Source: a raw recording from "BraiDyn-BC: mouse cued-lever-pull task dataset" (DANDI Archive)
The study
A data collection pairing wide-field cortical calcium imaging with behaviour in 25 mice over 15 sessions of learning to pull a lever with the right forelimb within 1 s of a tone and hold it for water.

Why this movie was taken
One session of many, not chosen for its content. Awake, head-fixed, water-restricted female VG1-GC#54 (VGluT1-Cre::Ai162, 120 days), training day 8 of 15. Excitatory neurons express GCaMP6s; signals are population activity, not single cells. Dorsal cortex through intact skull: olfactory bulbs top, visual cortex bottom, left hemisphere left. Left panel: blue-excited fluorescence, fixed contrast. Right: blue minus violet dF/F (reduces blood-flow signal; some remains on vessels), against each pixel's 25th percentile in this clip, -5.4% (black) to +21.8% (white). 199 frames, 0-59.4 s, each averaging 9 raw frames (about 0.3 s), blurring faster events; no spatial scale. Tones at 3.9 (missed), 11.4, 37.8 and 56.1 s (successful pulls); water at 11.8, 38.2, 56.4 s. Other lever pulls occur between trials; longest 38.1-41.3 and 56.3-58.5 s. Main licking: 3.7-7.7, 10.3-18.1, 38.2-46.0, 56.5-59.3 s.

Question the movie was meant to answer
How does activity across dorsal cortex vary in space and time relative to tones, pulls, licking, water and body movement?

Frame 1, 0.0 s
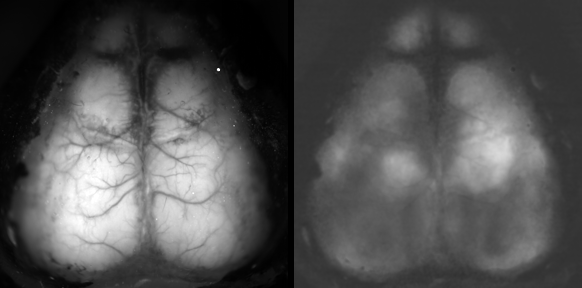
The dorsal cortex of this mouse is a sheet of linked sensory and motor maps, and its VGluT1-lineage excitatory neurons carry GCaMP6s, which brightens as spiking and synaptic input raise calcium. Each point pools many cell bodies and much neuropil, and the slow indicator outlasts the activity that drives it. In rodents, each hemisphere's limb areas mainly serve the opposite side of the body, so the trained right forelimb should engage left motor and somatosensory cortex, while licking tends to recruit orofacial areas on both sides. The session asks how these maps combine as the mouse hears a tone, pulls, licks and gets water.

No tone or main licking bout is under way, yet the cortex is already active. Excitatory populations in right central sensorimotor cortex, probably limb and trunk territory, are strongly elevated over a wide area. On the left the activity is concentrated in a smaller medial patch, probably near hindlimb cortex, and a weaker lateral zone. Posterior visual and retrosplenial cortex are modestly raised too, by about 4–6%, roughly half the central level, so a mild widespread elevation underlies the regional peaks. The right-sided bias could reflect left-limb movement or a postural adjustment, but spontaneous activity or decaying calcium from before the clip would look similar. The olfactory bulbs are moderately raised, possibly with sniffing.

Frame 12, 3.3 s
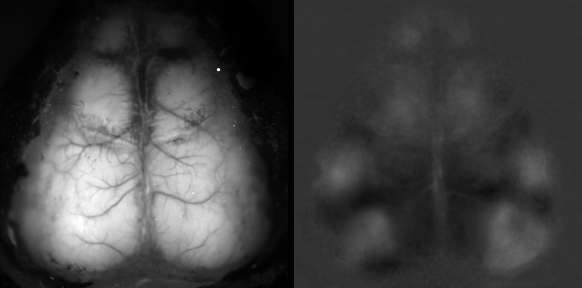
The limb and trunk sensorimotor populations finish a brief bout of activity, and the cortex shifts to a different, more symmetric pattern before the tone. The right central zone stays strong, rising slightly to a peak at 0.3 s and spreading backward at 0.6 s, so it was not simply calcium left over from before the clip. A short burst of licks at 0.4–1.0 s falls on this bout and may share its cause. The right zone and the left medial patch then fade together and are nearly gone by 2.7 s. That pace is compatible with the drive ending and GCaMP6s decaying, without active suppression.

Posterior cortex, probably visual, first dips to its lowest between 1.2 and 1.8 s, then activates on both sides by 2.7 s, more broadly on the right. Paired lateral patches, probably whisker or face somatosensory cortex, rise alongside, with weak medial frontal activity, while the olfactory bulbs decline. With the tone and main licking still to come and little body movement on the load sensor, this looks like an internal state change, whisking or an eye movement, though none can be confirmed here. The dark bands between patches mean low activity or residual blood signal, as on the midline vessel.

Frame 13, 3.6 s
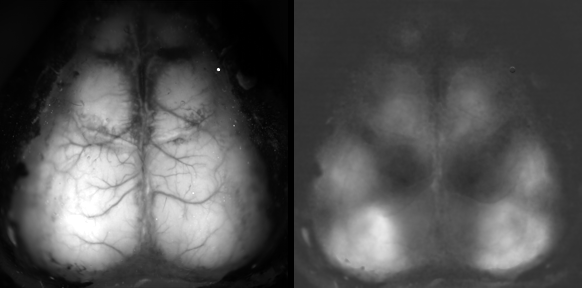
Visual cortex on both sides activates abruptly, together with lateral somatosensory and medial frontal populations. The posterior patches brighten sharply within one 0.3 s step, and the left, weaker at 3.3 s, catches up and peaks along its medial part. Medial posterior cortex, probably retrosplenial, also lifts modestly from its low level, while the central limb and trunk zones stay near baseline. The surge is therefore broad but selective, and it spares the territory active at the start of the clip.

The near-mirror pattern suggests a drive shared by the hemispheres, through thalamic or neuromodulatory input or callosal links. Licking starts at about 3.7 s, so this frame may include its onset. The frontal and lateral rise could partly reflect orofacial movement or its preparation, and the visual rise arousal or an eye movement. The tone at 3.9 s cannot explain a pattern already building by 2.7 s.

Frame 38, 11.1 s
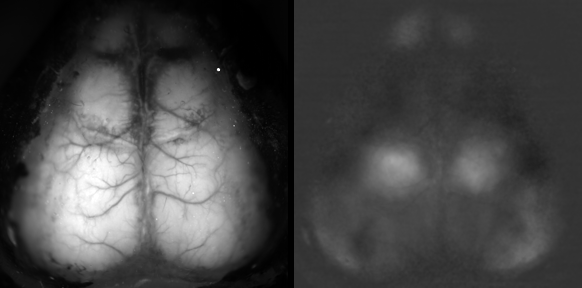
As the mouse licks through the missed trial, cortical activity moves from visual to sensorimotor territory, and once the animal falls still, visual cortex surges again. By 4.8 s the 3.6 s surge has collapsed, while anterolateral frontal cortex, lateral face-side cortex and the central limb and trunk zones are active on both sides. This fits licking combined with body movement. The orofacial-side activity weakens by 6.0 s although licking continues, so it does not simply track the bout. The central zones surge again at 7.2 s, the right over a wider area, shortly after a brief pull at 6.3 s.

Licking ends at about 7.7 s, and by 8.7 s this activity is gone. At 9.0 s both visual cortices jump to about 16–19% within one 0.3 s step, with no tone, pull or lick and almost no body movement on the load sensor, so an internal drive or eye movement is likely. The central and lateral populations meanwhile sink below reference, most at 9.9 s, as expected if movement-related drive is withdrawn, though residual blood signal could deepen the dip.

Licking resumes at 10.3 s, and visual cortex surges a second time at 10.5 s, with retrosplenial cortex. By 11.1 s paired central patches have replaced it, stronger on the left (10% against 6%), with frontal cortex quiet. Because they precede the 11.4 s tone, they cannot be a response to it. Licking posture or limb preparation could explain them.

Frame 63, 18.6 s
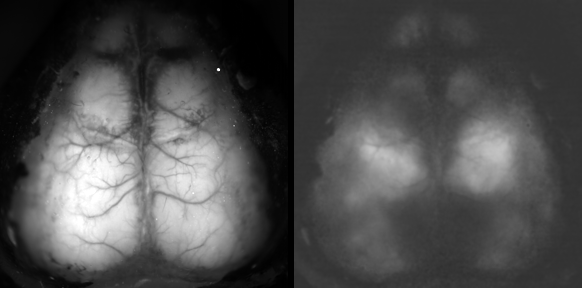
The successful trial recruits frontal and sensorimotor cortex on both sides, then activity contracts to the central limb and trunk zones, which revive around two further pulls. By 12.3 s, after the tone, pull and first water, anterolateral frontal, lateral face-side and central populations are strongly active, while most of posterior cortex stays low. The left central zone is stronger (about 15% against 8%) and extends to a lateral focus at 21%, twice its right counterpart, as expected if the right forelimb engages left forelimb cortex. However, a left lead preceded the tone, and pull, reward and licking overlap too closely to separate.

Frontal and lateral activity falls by 13.5 s and is nearly gone at 15.0 s, although licking lasts until 18.1 s. This again suggests stronger recruitment at the start of consumption than during sustained licking.

From 15.3 s the paired central patches regrow, beginning about a second before an untimed pull at 16.4–16.6 s, at which the left again leads (15% against 9%). During a longer pull at 17.5–18.4 s the right catches up, and by 18.6 s the two are similar, the right over a broader area, with weaker medial frontal and visual activity. The pulls probably account for much of this second rise, whose early start suggests preparation or posture, and its right-sided growth suggests movement beyond the right forelimb.

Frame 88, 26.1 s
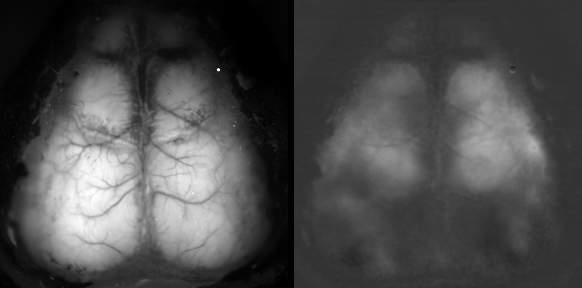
With the main licking over and no tone or water due, visual cortex surges three times, and brief untimed pulls accompany much of the activity. The central limb and trunk zones collapse by 19.8 s as right visual cortex activates largely alone, so the hemispheres need not fire together. At 20.1 s both visual cortices surge, left more strongly. Frontal and lateral populations join at 20.4 s, as the mouse pulls and licks at 20.5 s. After a widespread low at 21.9 s, visual cortex surges again at 22.2 s, right more strongly. At 22.5 s frontal and retrosplenial cortex reach about 8–12%, with another brief pull and lick. Visual activity leading frontal activity by about 0.3 s fits arousal or preparation before a movement. A third surge at 24.3 s, among the largest so far, has no recorded pull or lick, so such movement is not required.

The central zones stay near or below reference through these surges, and at 24.9 s they dip deeply, probably because ongoing firing falls, through withdrawn drive or local inhibition, although residual blood signal could contribute. By 26.1 s the same zones have rebounded alongside frontal and lateral face-side populations, as the mouse pulls and licks at 25.7–26.3 s. The rise is somewhat larger on the right, so a right-forelimb pull does not always favour left cortex; posture or the other limb may contribute.

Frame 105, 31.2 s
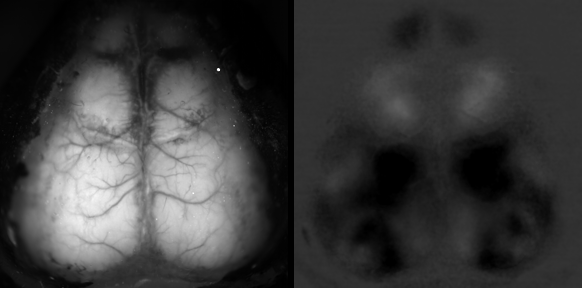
Excitatory populations switch again from sensorimotor to visual activity, then settle into widespread low activity. The 26.1 s recruitment contracts to the central limb and trunk zones by 27.0 s and nearly fades by 27.9 s. Visual cortex, already locally active on the right, engages on both sides by 28.8 s and peaks at 29.1 s at about 20%, while the central zones lie slightly below reference. At 29.4 s frontal, lateral and especially retrosplenial populations (12%) join, sparing the central cores, as the mouse makes a brief pull and lick. This repeats the order seen at 22.2–22.5 s: visual cortex first, frontal and retrosplenial cortex about 0.3 s later. Because visual cortex rises before the recorded contact, arousal or preparation seems likelier than feedback from the movement, though an eye movement or whisking remains possible.

The surge largely collapses by 30.3 s, lasting longest in right visual cortex. By 30.9 s most of the cortex is low and the central zones reach the bottom of the display range. At 31.2 s they and parts of visual cortex are still well below reference, while paired frontal patches, probably motor cortex, rise weakly. Withdrawn drive or local inhibition could lower firing selectively there; delayed, incompletely corrected blood flow might deepen the dips, although they follow cortical territories more than vessels.

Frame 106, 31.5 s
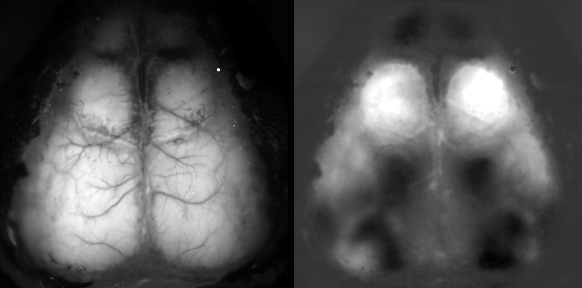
Frontal cortex on both sides, probably motor cortex, fires in a sudden, strong burst as the mouse makes a brief untimed lick and pull at 31.6–31.7 s. The weak paired frontal patches of 31.2 s were evidently its leading edge: within one 0.3 s step they expand across most of each frontal lobe, to about 17% on the left and 22% on the right. Lateral face-side cortex rises with them, and a small posterolateral visual patch rises on the left.

The central limb and trunk zones recover only to about reference, keeping dark cores, and much of visual cortex stays low. Frontal drive can therefore accompany a brief pull without strongly engaging the central zones, unlike at 12.3 s. The frontal and lateral pairing fits the orofacial side of this movement or its preparation, whereas the right bias is not what right-forelimb control alone predicts. The burst is also present in the uncorrected fluorescence of a nearly motionless brain, so it is not made by the blood-flow correction. In some GCaMP6 mouse lines, brief epileptiform flashes exceed 10% (PMC5604087); the coincident movement makes that less likely here, but a single event cannot exclude it.

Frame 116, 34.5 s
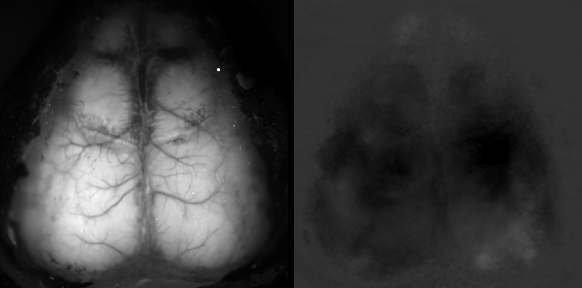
The frontal burst fades within about a second, and excitatory activity passes weakly to other territories before much of the cortex goes quiet. Frontal signal drops to about a third of its peak by 32.1 s and is almost gone by 32.4 s. That pace matches the visual surges in this clip and the half-decay of about 0.4–0.65 s reported for GCaMP6s in Thy1 mouse lines (PMC4177405), so a brief drive that simply ends explains it.

Frontal and anterolateral cortex sit below reference at 33.0 and 33.9 s. Reduced firing is possible, but delayed blood inflow after the burst could also contribute, since the midline vessel darkens too. The central limb and trunk zones recover into a weak, paired rise at 33.6 s, just after another brief pull at 33.2 s that the frontal populations do not visibly join. The olfactory bulbs rise from their earlier dip, perhaps with sniffing.

By 34.5 s the central zones have fallen deeply, more so on the right, while right visual cortex is weakly active. The load sensor records almost no body movement from 34 s, so withdrawal of movement-related drive probably dominates this dip, with local inhibition also possible.

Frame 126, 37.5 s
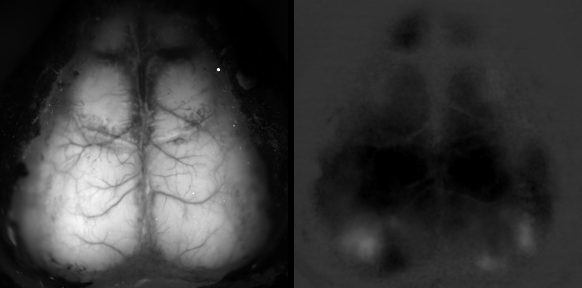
Visual cortex goes through another, weaker bilateral surge, then the central limb and trunk zones fall back to a deep, symmetric low just before the tone. Visual activity, right-sided at 34.5 s, involves both hemispheres by 35.1 s, with weak retrosplenial activity, and reaches about 10% in compact lateral visual patches at 35.7–36.0 s, half the height of the surge at 29.1 s. No pull or lick is recorded and the body is almost still, so an internal drive or eye movement is likelier than limb movement or licking. By 36.3–36.6 s it has weakened, while lateral and central somatosensory populations rise modestly. This sequence could be a spreading wave or separate drives in turn; a right posterior visual focus outlasts it at 36.9 s.

By 37.5 s both central zones reach the bottom of the display range, as they did at 24.9, 31.2 and 34.8 s, leaving small visual foci. A fall this far below reference within about 0.6 s suggests that ongoing firing drops, perhaps as the mouse becomes still, though vessel outlines show residual blood signal. The olfactory bulbs fluctuate repeatedly, perhaps with sniffing.

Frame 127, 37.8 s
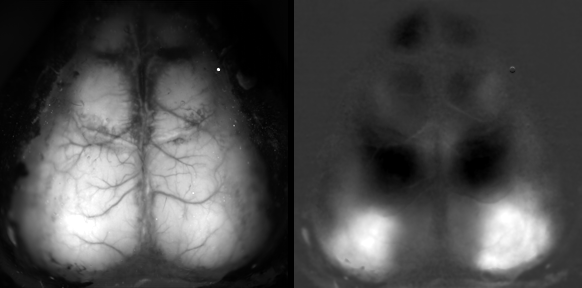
Visual cortex on both sides fires in a strong, nearly synchronous surge as the tone arrives, while the central limb and trunk zones stay deeply low. Within one 0.3 s step, the small posterior foci of 37.5 s give way to broad territories at about 20%, reaching the top of the display range in places, with a more modest retrosplenial rise between them. This frame probably spans tone onset, so sound-evoked arousal or cross-modal input could contribute. However, similar surges at 9.0, 20.1, 22.2, 24.3 and 29.1 s had no tone. Those at 20.1, 22.2 and 29.1 s came just before brief pulls or licks, as this one comes just before the 38.1 s pull, so preparation or arousal before movement is another candidate, and an eye movement remains possible.

The central dips shrink to compact cores as the surrounding cortex recovers, which fits local withdrawal of firing or inhibition better than a blood signal alone. Left forelimb-side cortex shows no clear rise yet, so strong pull-related recruitment is not visible.

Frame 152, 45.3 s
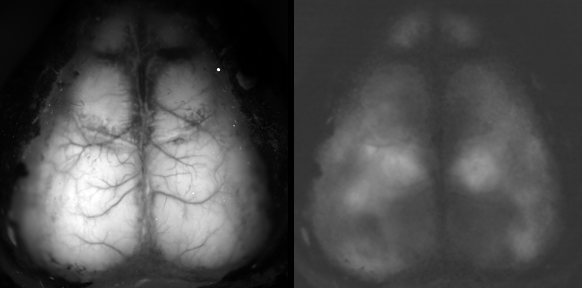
The rewarded pull swings excitatory activity from visual to sensorimotor cortex, and the left central zone dominates while the lever is held. By 39.0 s the visual surge has halved, to fade by about 41 s, and the deeply low central limb and trunk zones have risen along with frontal and lateral cortex on both sides. At 40.2 s the left central zone is clearly stronger than the right (17% against 9%) and extends laterally, and it stays stronger at 41.4 s, just after the long hold ends. By 42.9 s, amid shorter pulls, the right has nearly matched it. This timing supports contralateral right-forelimb drive more strongly than the first success did, although licking and posture still overlap.

Frontal activity is more modest than in the first success but lasts longer: right frontal cortex holds at about 4–7% through the hold and is low only by 44.1 s, with licking still under way. Visual activity returns from 42.9 s and reaches 8–10% at 44.1 s, beside still-active central zones, so the two territories can be active together. By 45.3 s compact central zones and lateral, probably whisker or face, cortex remain active. The olfactory bulbs rise from 41.4 s, perhaps with sniffing. The midline vessel's brightening and later darkening is probably residual blood signal.

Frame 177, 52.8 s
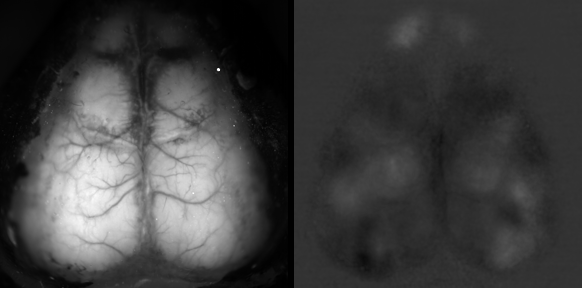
Activity in the central limb and trunk zones outlasts consumption, then falls toward a quieter cortex, briefly revived by two pulls. The main licking ends at about 46.0 s, yet both zones stay active through 47.4 s. The right is stronger at 46.5 s, with a band reaching lateral, probably whisker or trunk, somatosensory cortex. Grooming-like limb movement, posture or whisking could sustain this. The zones then sag, the left to about 3% at 48.3 s, and rebound together to about 10% by 48.9 s, around a brief pull and licks at 48.5–48.8 s.

Right visual cortex is already active from 45.3 s, and both sides are raised by 49.2 s while the central zones are still active, so the alternation between visual and central activity is a tendency rather than strict mutual exclusion. By 50.4 s the central zones have collapsed, leaving posterior visual foci and modest retrosplenial activity. They return more weakly at 51.3–51.6 s, the right extending forward, again with a brief pull and licks (51.0–51.2 s). Only traces remain at 52.8 s, with frontal cortex and a left visual focus below reference. The load sensor falls to about half its average by the end, so waning movement is likely, with waning arousal possible and residual blood signal darkening the midline. The olfactory bulbs stay raised, mainly the left.

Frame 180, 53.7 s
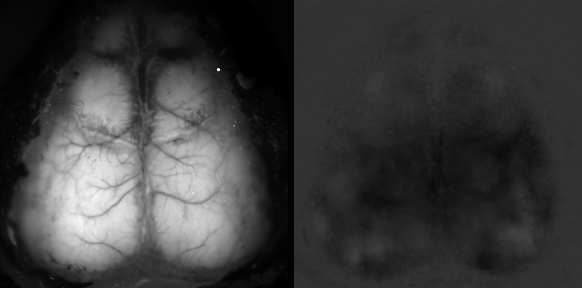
The cortex completes its slide into a quiet state, with firing probably falling across both hemispheres well before the 56.1 s tone. The last traces of central limb and trunk activity hold through 53.1 s and fade by 53.4 s, the left more completely. By 53.7 s the central zones and neighbouring medial and lateral cortex lie below reference on both sides. Withdrawal of movement- or arousal-related drive would explain this. The low is shallower and less confined to the central zones than at 37.5 s, and it includes the midline, so residual blood signal may contribute more here.

The quieting is not uniform. Right visual cortex brightens slightly at 53.1 s and then weakens, while its left counterpart recovers from its dip to a faint focus. Frontal cortex returns to about reference, with weak paired patches, as the central zones deepen. The olfactory bulbs, raised until 53.4 s, drop to or below reference within one 0.3 s step, perhaps as a sniffing bout ends, though so fast a fall could include blood-signal or motion error.

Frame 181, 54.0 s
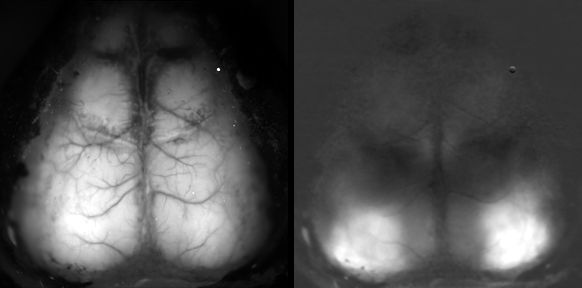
Visual cortex on both sides fires in an abrupt, strong surge, so the quiet state of 53.7 s was only a brief lull. Within one 0.3 s step, the faint posterior foci become broad territories at about 18–22%, reaching the top of the display range, the right extending farther forward along its lateral side. Retrosplenial cortex between them rises modestly. So near-simultaneous a rise fits a drive shared by the hemispheres, such as thalamic or arousal-related input or an eye movement, better than slow spread across cortex.

The central limb and trunk zones stay low, near or somewhat below reference, while small medial patches beside the midline and frontal cortex lift slightly. The surge resembles 37.8 s, but the next tone is about 2 s away, which weakens the case that the earlier one needed a sound. Nor has any pull or lick been recorded for almost 3 s, and the load sensor is well below average, so like the surge at 9.0 s this one needs no overt movement of the kinds measured here. The olfactory bulbs remain low.

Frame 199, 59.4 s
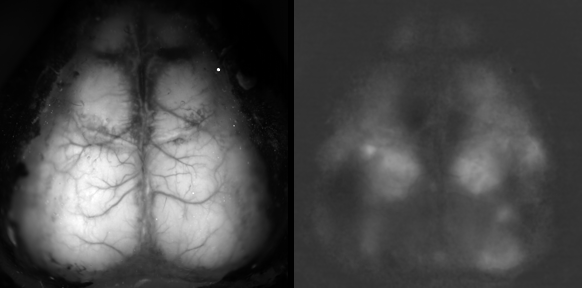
The third rewarded trial again swings the cortex from a quiet state into sensorimotor drive, which then contracts toward the central limb and trunk zones. The 54.0 s visual surge collapses by 54.9 s, and left visual cortex stays at the display floor from 55.2 to 56.1 s. The right sinks to the floor too at 55.5 s but re-ignites from its posterior edge at 55.8 s. Withdrawn firing or inhibition could cause these dips, deepened by delayed blood inflow. The central zones are also low just before the tone, so a successful pull again needs no sustained central activity beforehand.

At 56.4 s, as the pull and water arrive, frontal and lateral face-side populations rise first, to about 6–8%. The central zones follow within 0.3 s, reaching about 8–11% at 56.7 s, while right visual cortex fires strongly (16% against 4% on the left). Frontal activity then wanes although licking continues, as in earlier bouts. The central zones stay active on both sides, the left extending to a small lateral focus that remains bright at 59.4 s, during a second pull. The left bias is slight and gone by 58.5 s, so this hold supports contralateral forelimb drive less clearly than the one at 38.1–41.3 s; posture and licking probably contribute.

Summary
Excitatory populations of dorsal cortex act as linked sensory and motor maps that switch between a few recurring patterns, most of them bilateral. One pattern centres on the central limb and trunk zones: right-biased at 0.0 s, strong on both sides at 18.6 s, and still active at 45.3 and 59.4 s. A second is an abrupt visual surge, nine times above about 12% (3.6, 9.0, 10.5, 20.1, 22.2, 24.3, 29.1, 37.8, 54.0 s), usually while the central zones are low; retrosplenial and frontal cortex sometimes follow about 0.3 s later (22.5, 29.4 s). A third recruits frontal and lateral face-side cortex, with the central zones early in rewarded trials (12.3, 39.0, 56.7 s) but with little central activity in the burst at 31.5 s, which accompanied a brief lick and pull. Between patterns, firing probably falls regionally, as in the dips at 24.9, 30.9 and 37.5 s.

After each success, frontal activity waned, slowly in the second, while central activity persisted or regrew. Shared thalamic, callosal or arousal-related input could pair the hemispheres, whereas movement probably adds side biases. The frames show the patterns, not these causes.

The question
Partly answered. Central activity tracks body movement: averaged over 2 s, it correlates with the load sensor at about r = 0.8, against about 0 for visual cortex. Pull, water and early licking coincide with bilateral frontal, lateral and central activity (12.3, 39.0, 56.7 s). Untimed pulls also accompany sensorimotor rises (16.5, 26.1, 48.9, 51.3 s). Left dominance during the first trial (12.3 s) and the long hold (40.2–41.4 s) fits right-forelimb control, but the left bias is slight at 56.7 s and reversed at 26.1 s. Low central activity before two successful pulls (37.5, 55.8 s) shows that sustained prior activation is unnecessary. No tone response can be isolated, because visual surges also occur without tones. In another, mostly idle mouse, missed tones drew no consistent visual surge. Three overlapping successes, one miss and no direct view of the body cannot separate pull, reward, licking and posture.

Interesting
Visual cortex surges on both sides within about 0.3 s. Five of the nine surges come within about 0.4 s before a pull or lick begins (3.6, 20.1, 22.2, 29.1, 37.8 s), which suggests arousal or preparation. Yet those at 9.0, 24.3 and 54.0 s have no recorded pull or lick, and in two other sessions of this mouse surges preceded pulls or licks no more often than chance. I am confident of the recurrence, not the link to movement. In self-initiated lever pulls, limb cortex predicted upcoming pulls earliest and visual cortex latest (PMC9671502). Pupil and eye tracking, darkness and thalamic silencing would test the cause.

The central zones fall locally below reference, on the right more than the left at 34.5 s and on both sides at 37.5 s. Withdrawn drive is likely where the load sensor shows stillness (9.9, 34.5 s); local inhibition is possible, and residual blood signal may deepen the dips. Body video, electrophysiology and interneuron imaging would help distinguish these.

A compact focus at the lateral edge of the left central zone recurs in the same place at 12.3, 18.6, 40.2, 45.3 and 59.4 s, without a clear right counterpart. It is strongest in the first and long pulls (21 and 17%) but not during every brief pull, and it reappears at the same site in a session six training days later. It could be a right-forelimb representation, but it lies near surface vessels; confidence is moderate that it is a stable site, low for its identity or any effect of training. Forelimb stimulation mapping and two-photon imaging would test it.

